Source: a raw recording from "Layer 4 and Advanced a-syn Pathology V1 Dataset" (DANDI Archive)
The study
Alpha-synuclein preformed fibrils, which seed Lewy-like aggregates, were injected into mouse primary visual cortex (V1), and neuronal calcium was later imaged there in live animals, in layer 4 (3-6 months after injection) and, in another mouse line, at an advanced stage of pathology.

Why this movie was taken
It is one of many recordings, a spontaneous activity run in Scnn1a-Cre:GCaMP8s mouse 1155, 4 months after injection. The file does not say whether this mouse got fibrils or was a control. Two-photon imaging of GCaMP8s, targeted mainly to layer 4 excitatory neurons; it brightens when they fire and does not label aggregates. Left: fluorescence, fixed contrast. Right: same field, rise above each pixel's 30th percentile in this clip (dF/F), black 0% to white +96%; fine speckle is noise, embossed edges are tissue motion. The clip is a 59.6 s excerpt (raw frames 1252-1851 of 3000, 10 per second), 4 averaged per frame, 150 frames about 0.4 s apart, so fast events are blurred. Frames were rigidly aligned, smoothed and downsized; bleaching is uncorrected. Scale not recorded; the picture may be rotated or mirrored.

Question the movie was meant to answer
Which cells in this V1 field change their calcium signal during a spontaneous run, when, and how are they arranged in space and time?

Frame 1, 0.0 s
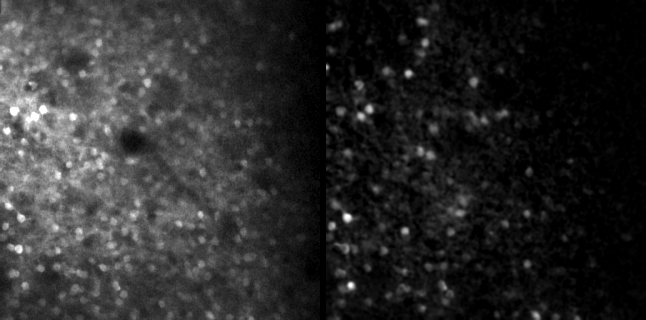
This is a field of V1 in a living mouse, where layer 4 excitatory neurons receive visual thalamic input, excite one another and pass the signal on, mainly to layer 2/3, while unlabelled inhibitory cells restrain them. When one of these neurons fires, calcium enters through voltage-gated channels and binds GCaMP8s, so its soma brightens and then fades as calcium is cleared. Alpha-synuclein normally works at presynaptic terminals, and seeded aggregates could disturb release or excitability. This run samples ongoing activity without a programmed stimulus, but the animal's treatment is unknown, so no pattern here can be assigned to pathology.

Hundreds of small somata sit in diffusely glowing neuropil, and the round dark gap among them is probably a blood vessel cut across. Labelling fades toward one side, so weak signal there may reflect expression or optics rather than silent neurons.

At this moment the network is sparsely active: a few dozen scattered somata are above their own baselines, a few strongly, while most neurons and most neuropil stay near theirs. Some active cells lie in pairs, which could mean shared input or chance. A single frame cannot separate new firing from decaying calcium.

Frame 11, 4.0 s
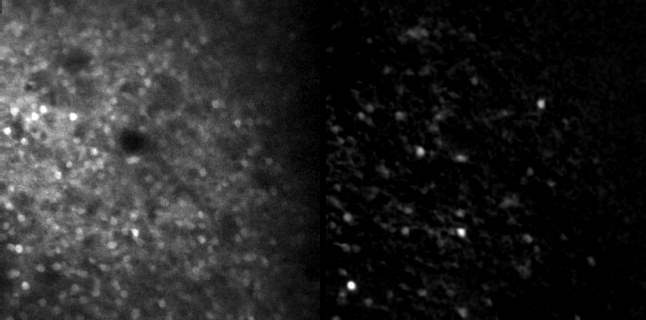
Activity is passing from one small set of neurons to another rather than rising across the whole field. Most of the cells active at the start sink towards baseline, mainly between 2.4 and 3.6 s, and neuropil also ends lower, consistent with fewer inputs and local axons firing. Individual neurons then flare at different times. One near the labelled edge of the field is already bright at the start, is strongest until about 2 s and has mostly faded by 4 s. One beside the vessel starts to climb at 2.0 s and is brightest at 2.4 s, while its close partner fades, so that pair is not locked together. Two well-separated cells light up at 3.6 s and are bright at 4 s.

One soma stays bright throughout. GCaMP8s usually decays within about a second after brief firing, so this cell is probably spiking repeatedly. The staggered flares probably reflect brief bursts, driven by fluctuating thalamic and recurrent input and cut short by inhibition, which is not imaged here. Slight tissue motion from 3.2 s makes fainter changes, including the one at the vessel's rim, unreliable.

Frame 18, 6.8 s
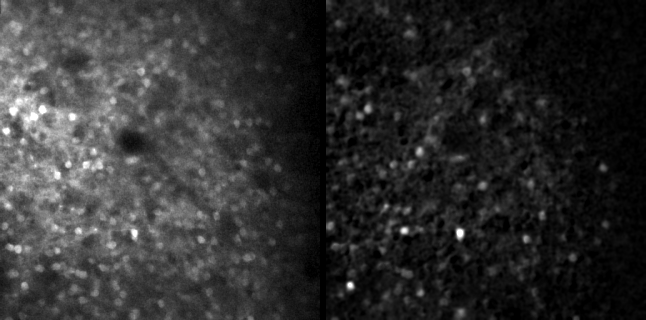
The layer 4 network is moving from scattered single-cell firing toward broader, weak activation, while a few neurons keep firing strongly. The two brightest somata stay high for the whole 2.8 s, too long for GCaMP8s to be just decaying from one brief burst, so both are probably spiking repeatedly. In contrast, a cell bright at 4 s toward the poorly labelled side loses about a quarter of its signal by 4.4 s and the rest only gradually up to 6.8 s, so it probably goes on firing weakly rather than giving one short burst.

Other neurons join at separate times: by 5.2 s one flares near the persistently bright cell and another on the densely labelled side, and both remain raised. The cell beside the vessel dims until about 6 s and is brighter again at 6.8 s, but it rises together with its surroundings, so renewed spiking is uncertain.

Neuropil glows faintly in patches from 4.8 s, then across most of the field at 6.4-6.8 s. Shared thalamic or recurrent input, perhaps with a change in arousal, could produce this, but tissue motion embosses these last frames, and a focus shift could contribute.

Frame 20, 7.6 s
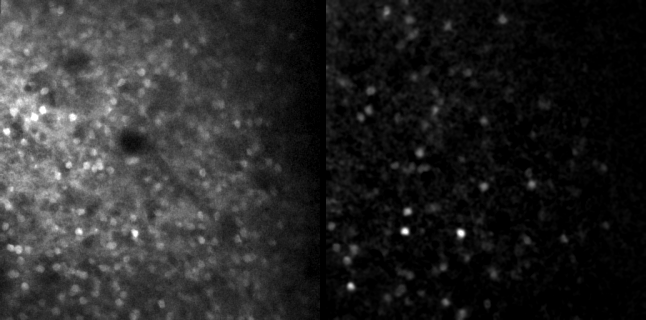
The layer 4 field returns to sparse firing: the weak, widespread neuropil glow persists at 7.2 s, then largely disappears by 7.6 s, while a small set of neurons stays active. A brief shared input ending, with calcium then cleared from axons and dendrites, could cause this. However, the motion embossing and the streak on the vessel's rim vanish at the same time, which weakens the earlier reading of broader network activation and makes a tissue or focus shift at least as likely.

Three strongly bright somata outlast the change, so they are probably still spiking repeatedly on their own drive. A close neighbour of one of them climbs from 6.8 to 7.6 s, against the falling background, so its rise is probably real firing; shared input or local excitation could link the two, but so could chance. Far away, another neuron flares at 7.2 s and is already fading at 7.6 s, like a short burst. The cell beside the vessel dims again, its renewed activity apparently brief.

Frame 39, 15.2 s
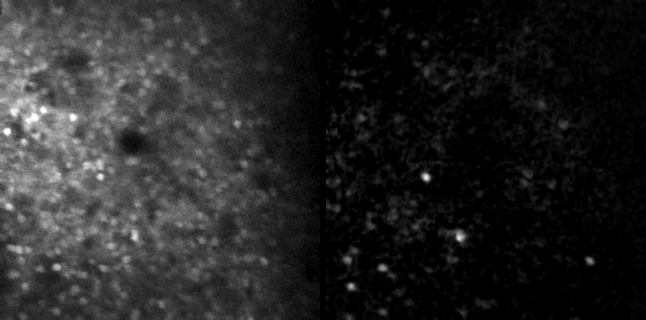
Activity in this layer 4 field keeps passing between scattered neurons, and none of the three bright somata at 7.6 s holds its firing. One fades by 10 s and does not recover. The longest-active one, raised since the start, declines in steps to baseline by about 12.8 s and is raised again from 14.8 s. The third weakens from about 11 s and is near baseline at 14 s. When signal returns there at 15.2 s, its centre lies about half a soma's width away, far more than the tissue moved, so a touching neighbour has probably begun to fire instead. Individual neurons thus alternate bouts of spiking with pauses, probably as synaptic drive fluctuates.

Two neighbours peak in turn, at about 9 and 10.8 s, each then fading. A soma near the vessel brightens from 12.0 s, is strongest at 14.0-14.8 s and is still high at 15.2 s, suggesting repeated spiking, whereas one far from it rises at 11.6 s, stays bright for about 1.6 s and has largely faded by 14 s. The close pair toward the labelled edge remains raised until 12.8 s, with the brighter partner changing, so shared input is possible but their firing is not identical.

The broad glow at 8.8 s coincides with motion embossing, and blur at 15.2 s makes the apparent quieting of weaker cells unreliable.

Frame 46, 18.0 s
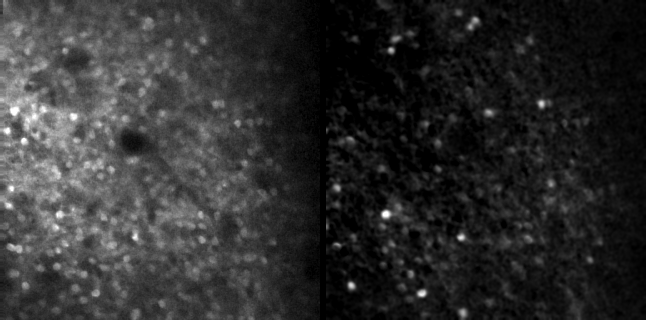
The active set in this layer 4 field largely turns over within 3 s, and more neurons are strongly active at the end than at the start. The cell near the vessel fades steadily and is near baseline by 17.2 s, its bout over. The soma that began firing at 15.2 s beside a previously active, touching neuron peaks at 15.6-16.4 s and stays high. The touching partner adds a smaller signal at first, which makes the spot look double until 16.8 s, and is near baseline by 17.6 s.

A new neuron rises at 15.6 s, is very bright by 16 s and stays so, probably through repeated spiking. Neuropil around it brightens at the same time, several nearby somata follow by 16 s, and both then partly fade, which fits a brief shared local input, although out-of-focus cells could add glow. Distant cells join later: one toward the poorly labelled side by 16.8 s, a close pair at the field's margin by 17.2 s, and two separated somata at 18 s. These staggered onsets argue against one synchronous event. Motion embossing at 17.6-18 s makes the faint widespread rise unreliable.

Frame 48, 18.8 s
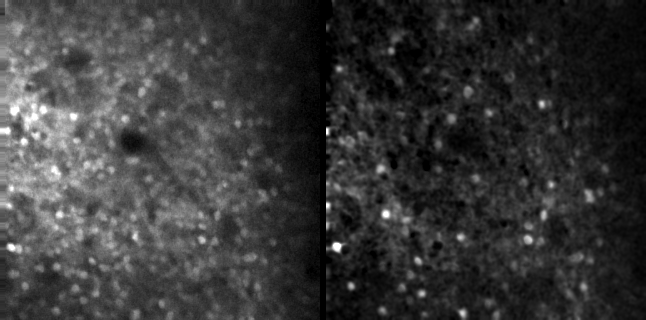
More layer 4 neurons become active within 0.8 s, while several that were firing at 18 s quieten, so this looks like recruitment with turnover rather than a uniform rise. The sharpest onset is in a soma at the densely labelled margin, which goes from a faint rim at 18.0 s to among the brightest by 18.4 s and stays so at 18.8 s, probably through a strong burst or continued spiking. The neuron that switched on at 16 s also stays bright, extending its bout to nearly 3 s. Across the field, a loose group toward the poorly labelled side starts to brighten at 18.4 s and is clearer by 18.8 s, while other bright somata dim, as expected when bursts end and calcium is cleared.

Neuropil brightens in every frame of the interval, first and most toward the poorly labelled side, where it reaches about 25% above baseline against about 15% on the densely labelled side. Widespread thalamic and recurrent input, perhaps with a rise in arousal, could drive both this and the added cells. The tissue's sideways shift is no larger than in frames without glow and peaks before the glow does, so sliding alone does not explain it. However, dark pits appear beside some somata, so a shift in focal depth may contribute to the glow and to the weaker new cells, including two above the vessel.

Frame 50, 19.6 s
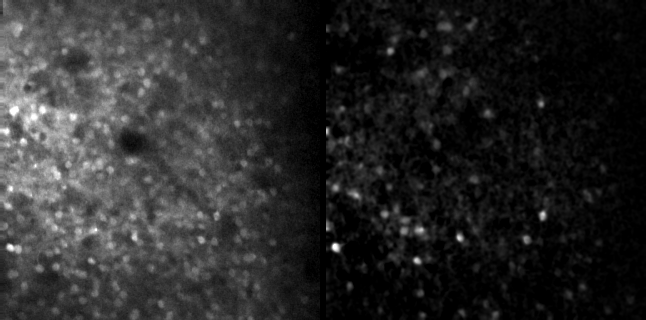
The layer 4 field loses its widespread activation within 0.8 s and returns to scattered firing, with about as many strong cells as at 18 s. Neuropil glow and most of the loose group toward the poorly labelled side sink by 19.6 s, as does the signal of the two cells above the vessel. A shared input ending, followed by calcium clearance, would do this. Tissue detail also matches its usual appearance better by 19.6 s, so a change of focus may have contributed to the last interval's glow.

One neuron toward the poorly labelled side rises against this decline: it completes a climb begun by 18.4 s with a sharp peak at 19.2 s and partly fades by 19.6 s, like a burst on top of weaker firing. A faint strand leads from its soma at the peak, possibly a dendrite filling with calcium as spikes spread back into it, though neighbouring neuropil could look similar.

The densely labelled margin soma stays bright, probably through continued spiking. Elsewhere on that side, a previously strong soma has dimmed sharply by 19.2 s, while two close neighbours stand out at 19.6 s; local input could shift activity between them, but so could chance.

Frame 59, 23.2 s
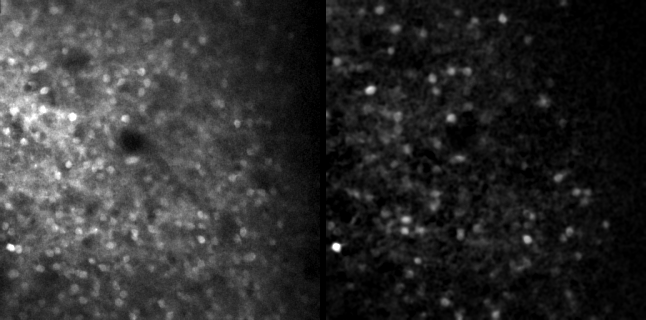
The layer 4 field moves from scattered firing to two local group activations, then to wider recruitment. One soma above the vessel flares at 20.0 s and is mostly faded by 20.8 s, consistent with a brief burst. A soma near the densely labelled edge dips at 20.0 s, then is the strongest cell from 20.8 s onward, probably spiking repeatedly.

On the densely labelled side, about half a dozen adjoining somata are raised together through most of the interval. The lead passes among them: one is strongest until about 21 s, and its close neighbour peaks at 22.4 s. Shared local input or mutual excitation could hold such a cluster active, though members that brighten separately are not locked together.

Neuropil above the vessel brightens as a small patch at 22.0 s, and at 22.4 s about four neurons in and around it light up together. This order suggests that shared thalamic or recurrent input reached the patch and drove these neighbours to spike; out-of-focus cells or a local focus shift could also contribute. By 23.2 s the glow has mostly faded while their somata stay raised.

Other neurons have joined by then: a very bright one on the densely labelled side, another beside the vessel, and several toward the poorly labelled side. Streaky motion at 20.8-21.2 s makes the weaker changes there unreliable.

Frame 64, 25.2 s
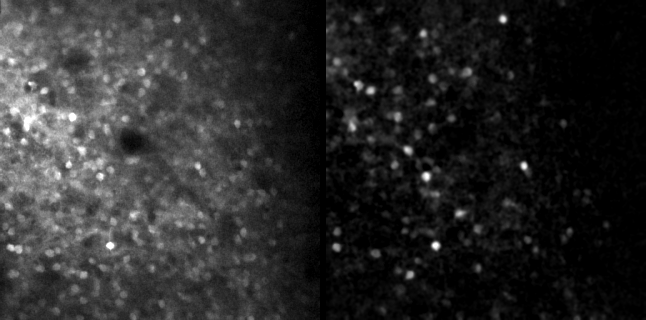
The layer 4 field hands activity over to a new set of neurons, mostly between the vessel and the densely labelled side, and the number of strongly active cells rises. The strongest cell at the densely labelled edge drops after 23.6 s, ending a bout of about 5 s that was broken only by a dip at 20 s. The soma beside the vessel fades after 24.0 s, and several cells toward the poorly labelled side sink, though a small focus shift could add to that.

A soma at the field's margin climbs from 23.2 s and is the brightest of all at 24.0 s. From 24.0 s, two neurons near the vessel and another farther from it climb step by step and are bright by 24.8-25.2 s. GCaMP8s responds to a spike much faster than this, so these ramps probably reflect accumulating calcium from repeated spiking. Another soma toward the poorly labelled side rises faster, nearing its peak at 24.4 s.

Neuropil on the densely labelled side glows at 24.0-24.8 s and fades by 25.2 s, while new somata within and near it stay raised. Little sideways motion accompanies the glow at 24.8 s. As at 22 s, this fits brief local input recruiting neighbours, but the near-simultaneous onsets do not show that one neuron drove another.

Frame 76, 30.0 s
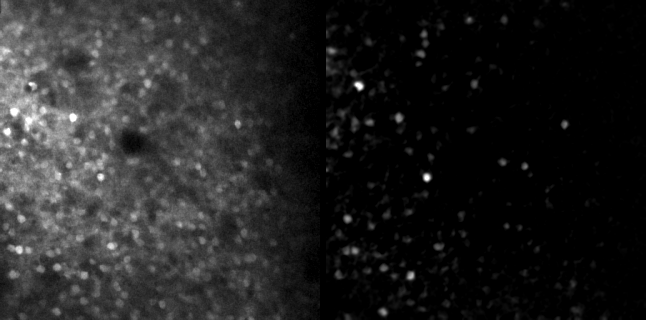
Layer 4 firing broadens before it narrows: more neurons are strongly active at about 27-29 s than at any earlier moment, and the field becomes sparser only in the last 1.2 s. One soma near the vessel, on its densely labelled side, stays very bright throughout. Calcium from a single burst would have cleared long before, so it is probably still spiking repeatedly. Another on the densely labelled side strengthens by 26.8 s and holds, while its close partner fades, so shared input, if any, does not keep them locked.

Other strong somata decline at different rates: one at the field's margin falls to about half by 26.8 s and then lingers, another far from the vessel fades gradually until about 28.4 s. New cells more than replace them. Three somata in a row are raised together by 26.0 s and hold until about 29 s, one near the labelled edge jumps at 26.8-27.2 s, and a neuron toward the poorly labelled side rises by 27.6-28.8 s beside a neighbour that stays active. Staggered onsets of this kind suggest a period of stronger overall drive, perhaps from arousal, rather than one synchronous input.

Between 28.8 and 30.0 s neuropil and most weaker somata drop across the field, leaving the two sustained cells dominant. Reduced shared input could do this, but the drop at 30.0 s is so abrupt and uniform that a focus or brightness change could contribute.

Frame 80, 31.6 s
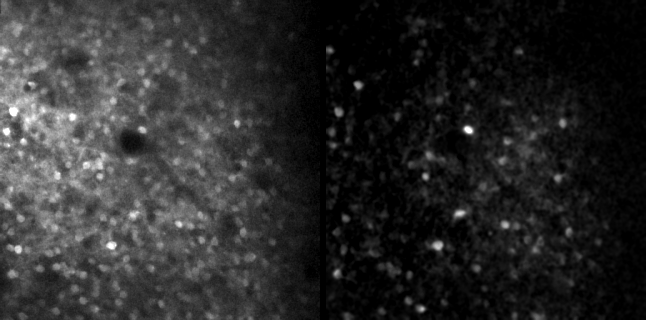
The layer 4 field passes from its two sustained neurons to a new set, then neuropil becomes more active around the vessel and toward the poorly labelled side. Both sustained somata dim in steps after 30.4 s, so their drive is probably waning and calcium is being cleared. A soma at the vessel's rim does the opposite: faint at 30.4 s, it is clear by 30.8 s and the brightest by 31.6 s, a climb that suggests repeated spiking. Two cells farther from the vessel brighten by 30.8 s and stay raised, whereas one toward the poorly labelled side peaks at 30.4 s and then declines.

Neuropil toward that side glows faintly from 30.4 s, then broadly at 31.6 s, with more weak somata, while the densely labelled side shows little glow. Regional thalamic or recurrent input could do this, and little motion embossing accompanies it. However, dim baselines there exaggerate small brightness changes, and a focus shift remains possible.

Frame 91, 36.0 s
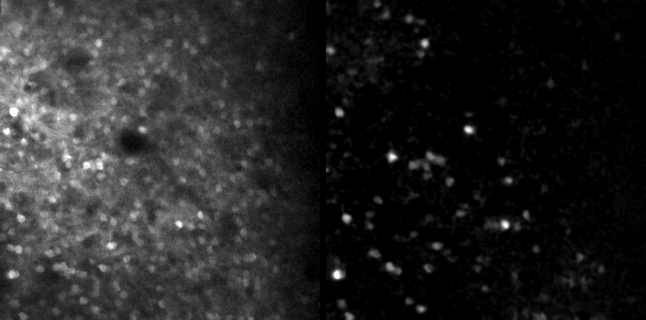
Layer 4 firing settles into several long bouts while further cells join, so the strongly active set grows between about 34 and 35.6 s. The glow that began toward the poorly labelled side spreads over the whole field at 32.0 s, with little sideways motion, and is over by 32.8 s, leaving that activation brief or partly a focus effect. The soma at the vessel's rim stays very bright until about 35 s and only then weakens slightly, so it has probably been spiking repeatedly for about 5 s.

Another neuron, beyond the vessel, climbs from 31.6 to 33.2 s and holds, and one at the densely labelled margin strengthens in steps until about 34.8 s and persists. Two other somata end their bouts: one fades by 33.2 s, while the other peaks at about 32 s and declines in stages. A cell at the densely labelled edge peaks around 32.4-34.0 s, then dims.

From 33.6 s, a new soma rises on the vessel's densely labelled side, and a small nearby cluster gains raised cells by 35.2 s. Shared local input could sustain this group, but its members do not start together. The very dark background at 36.0 s may partly reflect a focus or brightness shift, whereas these somata remain clearly active.

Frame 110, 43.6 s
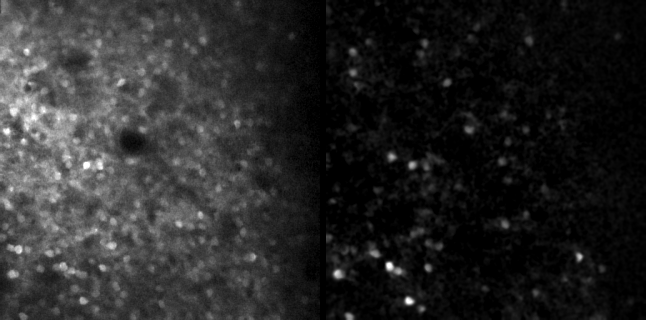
Layer 4 activity shifts from the long bouts near and beyond the vessel to neurons farther from it. The neuron beyond the vessel falls in steps between 37.2 and 38.8 s. The vessel-rim soma instead wanes from about 38.4 s and is still slightly raised at 43.6 s, too slow for simple GCaMP8s decay, so its spiking probably tapers. The densely labelled margin soma stays bright throughout, probably still spiking.

The small cluster narrows: one member strengthens by 38.4 s and persists, another stands out only around 40.0 s, and most others fade. Its cells are therefore not locked together, even if they share input.

Far from the vessel on the densely labelled side, one soma flares three times, near 39.2, 40.8 and 42.4 s, dimming between, as repeated bursts would do. Neuropil around it glows from about 40.8 s, most strongly at 42.4 s, while the rest of the field brightens less. Another soma flares at 42.4 s and has dimmed by 43.6 s, while two more distant neurons are bright in both frames. The glow then fades, whereas one of a nearby pair strengthens. A brief regional input could recruit some of these cells, though a focus shift may add to the glow.

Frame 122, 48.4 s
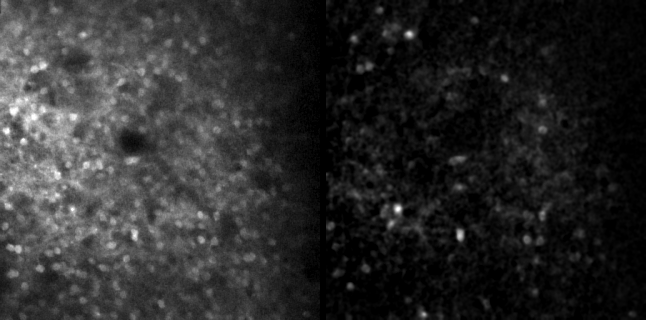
Layer 4 activity winds down over about 3 s, then restarts in a different set of neurons. The bright somata far from the vessel on the densely labelled side fade in stages from 44.4 s and are near baseline by 47.6-48.4 s; the strong cell toward the poorly labelled side is faint by 46.0 s. The paired cells near the vessel weaken too, so these long bouts probably end as synaptic drive falls and calcium is cleared. By 46-47.2 s the field is quieter than at any earlier time, with only a handful of neurons clearly raised. A few brief flares interrupt the decline, one at 44.8-45.2 s, another at 46.4 s and a third at 47.2 s, each fading within one to two seconds, like short bursts.

Below the vessel, a soma appears by 46.4 s and is brighter at 48.4 s, suggesting repeated spiking; it is at the site of the pair of touching neurons active earlier. On the densely labelled side one neuron is raised at 47.6 s, and its neighbour becomes far brighter by 48.4 s, amid glowing neuropil. Local input could recruit both, though this order does not show that one drove the other. A distant soma at the field's margin also climbs from 47.6 to 48.4 s.

The dark backgrounds at 45.2 and 46.8 s and the stretched signal at the vessel's rim probably include focus or motion changes, so the wider glow at 48.4 s is uncertain.

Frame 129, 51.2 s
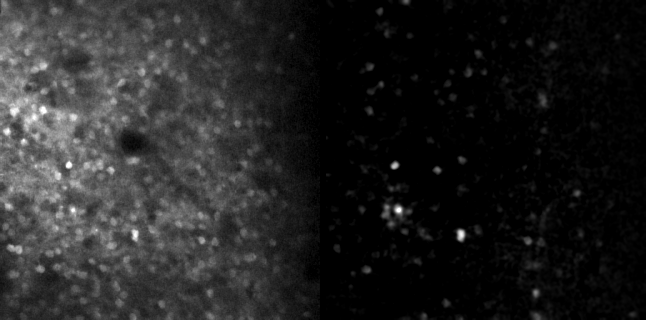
Layer 4 activity narrows to a few strongly firing neurons as the broader glow subsides. The bright soma on the densely labelled side and the signal below the vessel stay high throughout, so both probably reflect repeated spiking. The second is elongated because two touching neurons are raised together there. A third neuron joins on the densely labelled side: it is raised at 49.6 s, very bright already at 50.0 s and somewhat weaker at 51.2 s, a rise over about 0.8 s that suggests a train of spikes. A weaker cell between it and the vessel appears by 50.0-50.4 s and persists.

Other bouts end. The distant margin soma fades stepwise to near baseline by 50.0 s, and a neuron toward the poorly labelled side peaks at 49.6 s, then is near baseline by 50.4 s.

Signal around the first bright soma contracts from diffuse neuropil to a compact cluster, perhaps active neighbours, its own dendrites or out-of-focus light. Falling shared input could explain the wider dimming, but the abrupt darkening at 51.2 s probably includes a focus or brightness shift. The vessel-rim signal becoming compact supports earlier motion.

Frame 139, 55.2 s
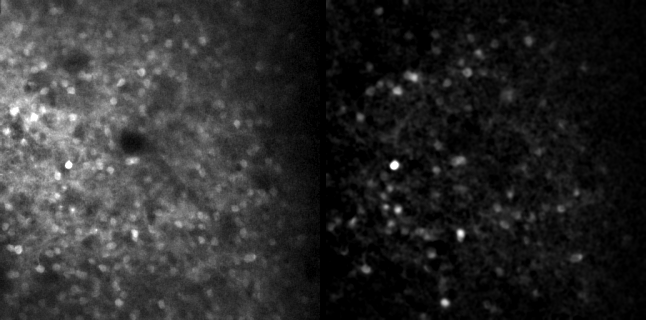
Layer 4 activity stays concentrated in a few long-firing neurons, but the lead passes between them and new cells join late. On the densely labelled side, the first bright soma peaks around 52.0 s and wanes in stages to 55.2 s, so its spiking probably tapers. The neuron that joined at 49.6 s holds at a lower level until 54.4 s, then becomes the strongest by 54.8-55.2 s, suggesting faster spiking. The two touching neurons below the vessel keep their shared spot bright for the whole interval, but one leads at 52.0-53.2 s and the other from 53.6 s, so they fire at overlapping yet separate times.

Shorter bouts overlap these. A cell above the vessel flares at 52.0 s and is faint by 53.2 s, like a brief burst; the weaker cell beside the vessel peaks at 52.4 s, then declines. A soma at the far margin below the vessel climbs by 53.2 s and persists. From 53.6 s one neuron above the vessel, toward the dense side, rises, and a neighbour joins by 55.2 s, possibly through shared input.

Neuropil glows broadly at 52.0 and 55.2 s but is dark at 53.2 s; shared input or focus shifts could explain this.

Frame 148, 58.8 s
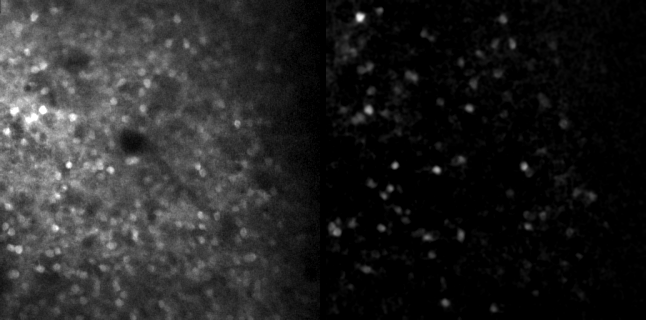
Layer 4 activity rises briefly around 56 s as new cells overlap the long bouts, then contracts to fewer and mostly weaker neurons by 58.8 s. The strongest cell on the densely labelled side stays very bright to 57.6 s and then falls in stages. The somata below the vessel and at the far margin fade more gradually over the same period, so their spiking probably tapers.

Recruitment begins at about 55.6 s, when a close pair at the dense side flares nearly together, then declines slowly over nearly 3 s. That near-common onset fits shared input. The neuron between the vessel and the strongest cell climbs at the same time to a peak at 56.0 s, dips and recovers by 57.6 s, suggesting renewed spiking, while another nearby peaks only at 57.6 s.

Neuropil in the dense corner glows at 58.0-58.4 s around a raised soma that becomes the brightest cell at 58.8 s, probably through local input. Two distant somata appear then too. The simultaneous background drop may include a focus or brightness shift.

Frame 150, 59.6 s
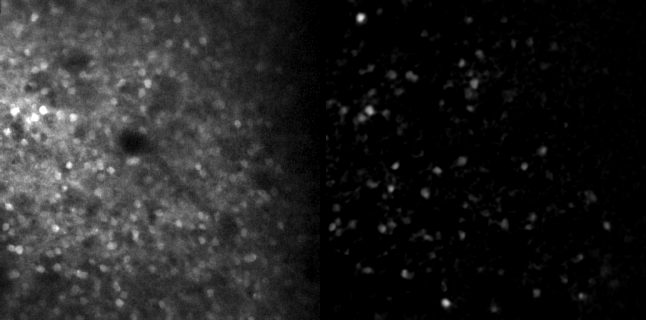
Layer 4 activity is still turning over as the clip ends, with no field-wide event and only a handful of strongly raised neurons left. The soma in the dense corner stays bright while the neuropil around it loses its glow, so it is probably still spiking after any local input has faded. The soma at the far margin below the vessel, which had faded, jumps again at 59.2 s and holds, suggesting a new bout. The neurons that first appeared at 58.8 s, including one toward the poorly labelled side, are already weaker by 59.6 s, like short bursts.

Above the vessel, one neuron brightens at 59.2 s as its neighbour fades, another local handover that could be chance. Two somata on the vessel's densely labelled side are newly raised only at 59.6 s, probably from fresh firing. The mottled rise at 59.2 s looks like motion or focus change, so weaker cells then are uncertain.

Across the minute, staggered bouts dominate. They last about 2 s on average, from a single 0.4 s frame to more than 10 s, with occasional local groups. Without the animal's treatment, this pattern cannot be linked to alpha-synuclein pathology.

